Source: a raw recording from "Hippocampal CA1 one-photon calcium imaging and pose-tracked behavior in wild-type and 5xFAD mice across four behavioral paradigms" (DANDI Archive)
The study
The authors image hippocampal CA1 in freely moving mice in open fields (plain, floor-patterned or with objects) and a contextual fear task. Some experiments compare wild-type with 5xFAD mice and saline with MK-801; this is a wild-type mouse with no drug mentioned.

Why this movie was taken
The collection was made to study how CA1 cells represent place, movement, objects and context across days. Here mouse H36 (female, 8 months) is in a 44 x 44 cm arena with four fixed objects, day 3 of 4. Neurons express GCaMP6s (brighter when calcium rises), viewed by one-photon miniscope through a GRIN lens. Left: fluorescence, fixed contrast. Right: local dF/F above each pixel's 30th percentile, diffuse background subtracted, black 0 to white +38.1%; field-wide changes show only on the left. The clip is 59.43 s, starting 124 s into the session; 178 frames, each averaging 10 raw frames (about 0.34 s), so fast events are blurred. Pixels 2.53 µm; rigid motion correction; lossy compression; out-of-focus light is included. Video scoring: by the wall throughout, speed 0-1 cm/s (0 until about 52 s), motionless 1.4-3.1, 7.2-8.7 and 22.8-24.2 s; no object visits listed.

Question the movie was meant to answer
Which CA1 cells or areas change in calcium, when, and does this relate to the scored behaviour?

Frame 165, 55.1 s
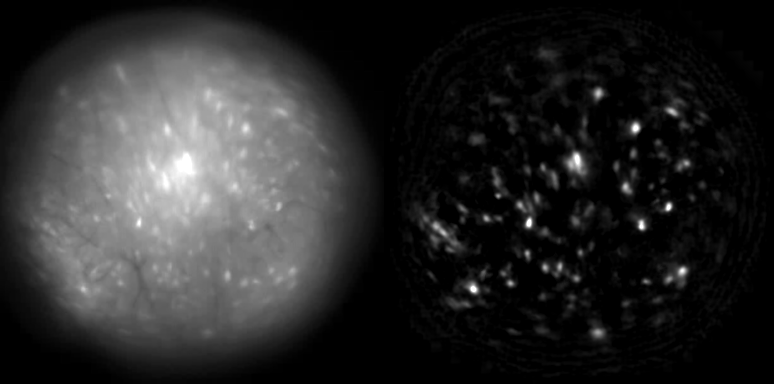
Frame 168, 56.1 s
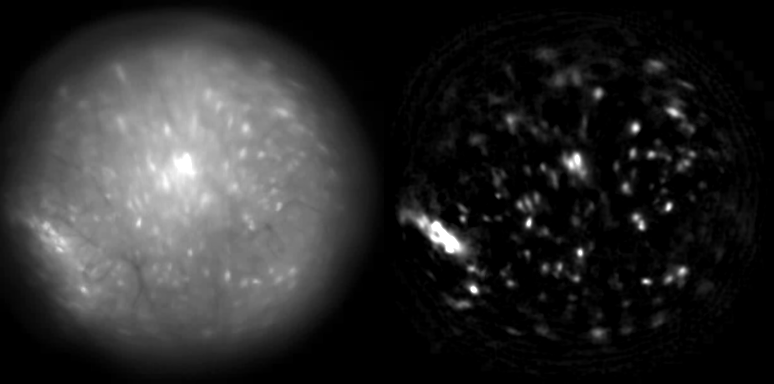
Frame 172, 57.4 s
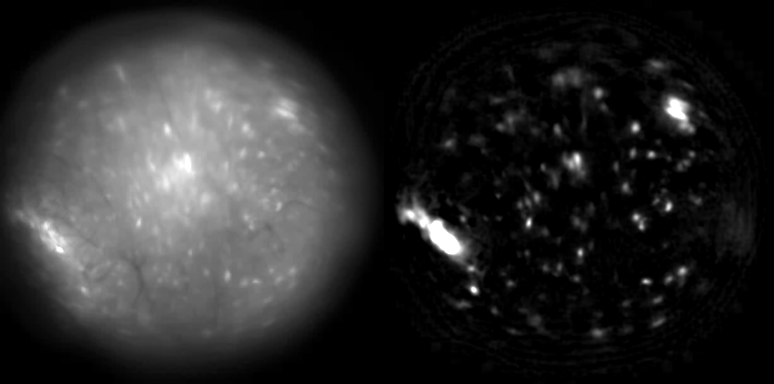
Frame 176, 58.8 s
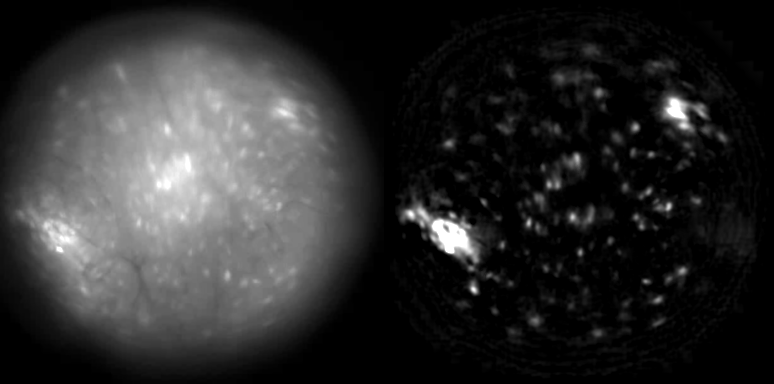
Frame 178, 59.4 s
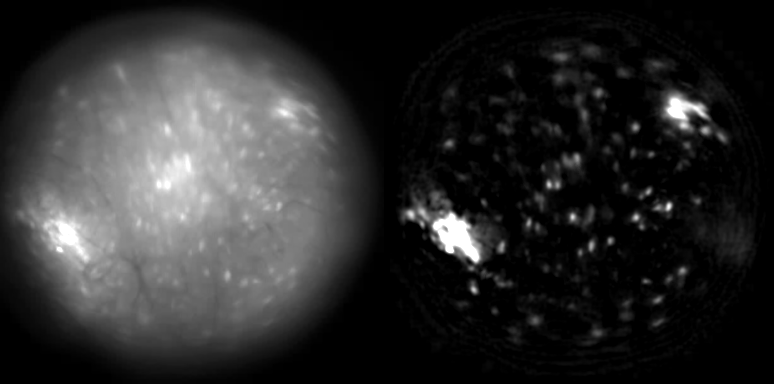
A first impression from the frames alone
A second regional event ignites at the opposite margin about a second after the first. Seen: a hazy neighbour of an active soma appears, merges at the ceiling by 57.4 s, and extends outward by 59.4 s, while tissue between the two sites shows only ordinary scattered activity. Notes report the same two sites in the same order on day 2. Bundles near this site were active earlier (27.2, 32.2 s) without spreading. Inference: two susceptible foci may share a common drive, or one may recruit the other through a pathway outside the imaged layer, since no front crosses between them.

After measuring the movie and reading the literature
Two distant hippocampal patches brighten in quick succession
In one mouse a second patch of hippocampus about two thirds of a millimetre from the first brightened 1.3 seconds after it, but a third patch did so in the same window and distant brightenings close in time are common in these recordings, so a link between the two sites is not shown.

What could not be shown comes first: a link between the two sites. Only two pairs, from one mouse, are available, and a similar search found distant local rises close in time in 5 of 6 clips.

What is seen. Near the end of a minute in which mouse H36 sat almost still by the wall, a patch of CA1 at the left margin brightens, and about 1.3 s later an upper-right patch 658 µm away does too (frames 166 and 170). The second begins around a cell already active at frames 153-157; hazy neighbours join and the patch grows outward from 84 to 1327 pixels (seen). No local signal crosses the tissue between them, though averaging ten raw frames would hide a fast front. Motion is negligible. The first reader's observation holds.

What was missed. Diffuse light climbs about 16% before either patch, and a hazy right-edge patch starts in between. So this is not simply a pair.

Does it repeat? On day 2 of the same mouse the left site starts at 138-141 and an overlapping upper site at 160. Order holds in 2 of 2, but the lag is about five times longer. The upper site also brightens modestly without the left at frames 71 and 129. The upper patch's 34% rise is matched by single events in H02 (45%), H26 (33%) and H33 (32%); only the left patch (78%) stands out.

Explanation. The left patch, and probably the upper one, look like local recruitment of many cells. This resembles calcium microwaves reported after high-titre synapsin AAV indicators in CA1 (PMC11265795); this mouse carries CAG-GCaMP6s at about 1x10^13 vg/mL. A day-2 displacement from left to a neighbouring site gives about 22 µm/s, inside the reported 5-25, if it is one event. Against: the patches are smaller, the promoter differs, and there is no LFP. I put this at 0.45; vigorous ordinary activity, or the start of a seizure cut off by the clip's end, remain open.
On the timing, a shared change in state and plain coincidence are about equally likely (0.4 each). A shared drive is favoured by the field rise before the left patch in both clips, but field rises over 6% occur in all 6 clips, two on day 2 without a left event, and blur could contribute. Direct recruitment is least favoured, because the lag varies and the upper cell was active first.

Source. The displayed record does not mention this and no paper was found. What would be new is only the repeated order, with n = 2. All H36 sessions would settle it.

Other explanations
1) Coincidence (0.4). For: distant local rises within 20 frames are found in 5 of 6 clips (16 pairs on H36 day 3, 103 on day 2, 25 H33, 20 H26, 56 H02, 0 H09); the upper disc peaks on its own on day 2 at f71 (11.4%) and f129 (6.9%; 12.7% at its day-2 centre) without a left event. Against: the two largest patches of day 3 fall within 4 frames; day-2 circular shift p = 0.04, one uncorrected test. Day-3 p of 0.0 is not informative because both traces simply end high.
2) Left recruits upper by a route outside the layer (0.1). For: same order in 2 of 2 pairs. Against: lag changes about five-fold; the upper soma was active before left in the main movie.
3) Beginning seizure or spreading event (about 0.1 as the nature of the patches). For: bright, growing, mouse near-immobile before. Against: day-2 patches decay and the mouse goes on moving. Day-3 outcome unseen, no EEG.
4) Ordinary movement-related activity (about 0.35 as the nature of the patches). For: speed first reaches 1 cm/s at about 52 s; day-2 left event falls during 7-13 cm/s running; rises of upper-patch size exist in three other mice. Against: left patch amplitude and dense cell recruitment.
5) Artefact (about 0.1). Base brightness is ordinary (93 and 98; tissue 91), sites at 0.73-0.75 of the lens radius, no motion. A small focus change is not excluded: relative sharpness falls 0.046 to 0.038, which added diffuse light also explains. The right-edge patch is hazy and dim-based and could be optical.

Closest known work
Nearest: PMC11265795 (opened, Results and Discussion passages): Ca2+ microwaves in CA1/CA3 after AAV-synapsin GCaMP or R-CaMP; 200-300 µm, 5-25 µm/s, plateau-like, titre-dependent. Same: CA1, wild-type mice among others, viral GCaMP6s, about 1x10^13 titre, neighbour recruitment. Differs: synapsin, two-photon; in passages read I saw no lagged pair of distant recurring foci. It says other promoters are not excluded. Left as new: only a possible CAG/miniscope case and the two-site order, n = 2.
PMC4770289 (opened at passages): kainate-induced flashes and field-spanning CA1 wave by microendoscope; drug-induced, whole field, 218% global rise.
PMC8775446 (opened at passages): AAV-DJ-CAG-GCaMP6s in CA1, no such event in passages found.
PMC5550430 (abstract only): drug-induced cortical seizures that start as standing waves and propagate by homotopic connectivity; analogy only.

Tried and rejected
Motion, ordinary saturation, unusual base brightness and a crossing front were tested and not found. Day-2 to day-3 registration: 0 degrees, 1 px, correlation 0.79. The day-2 upper patch lies about 13 px (33 µm) away and its lower ROI stays flat: overlapping, not identical. My earlier idea that the field rise is a distinctive trigger was weakened: such rises occur in 6 of 6 clips. A claim that no comparable pair exists in other mice was dropped after a check. The distant-pair counts are not a calibrated null, since clips differ in activity and drift. H26 events seen are mainly single cells with dendrites, and field-edge rises at f121 and f155 there look whole-rim. H02 and H09 viewed as 15 frames each: cell clusters and scattered cells.
Processing: the left panel is a 10-frame average with rigid correction and fixed contrast, so onsets are good to about 0.34 s and order at 4 frames is safe; averaging hides any fast front. The right panel's 30th percentile baseline and 50 px median subtraction exaggerate late rises and hide field-wide ones, so measurements used the left panel. One-photon projection can merge layers: patch size may include blur. Excerpting cut off the end.

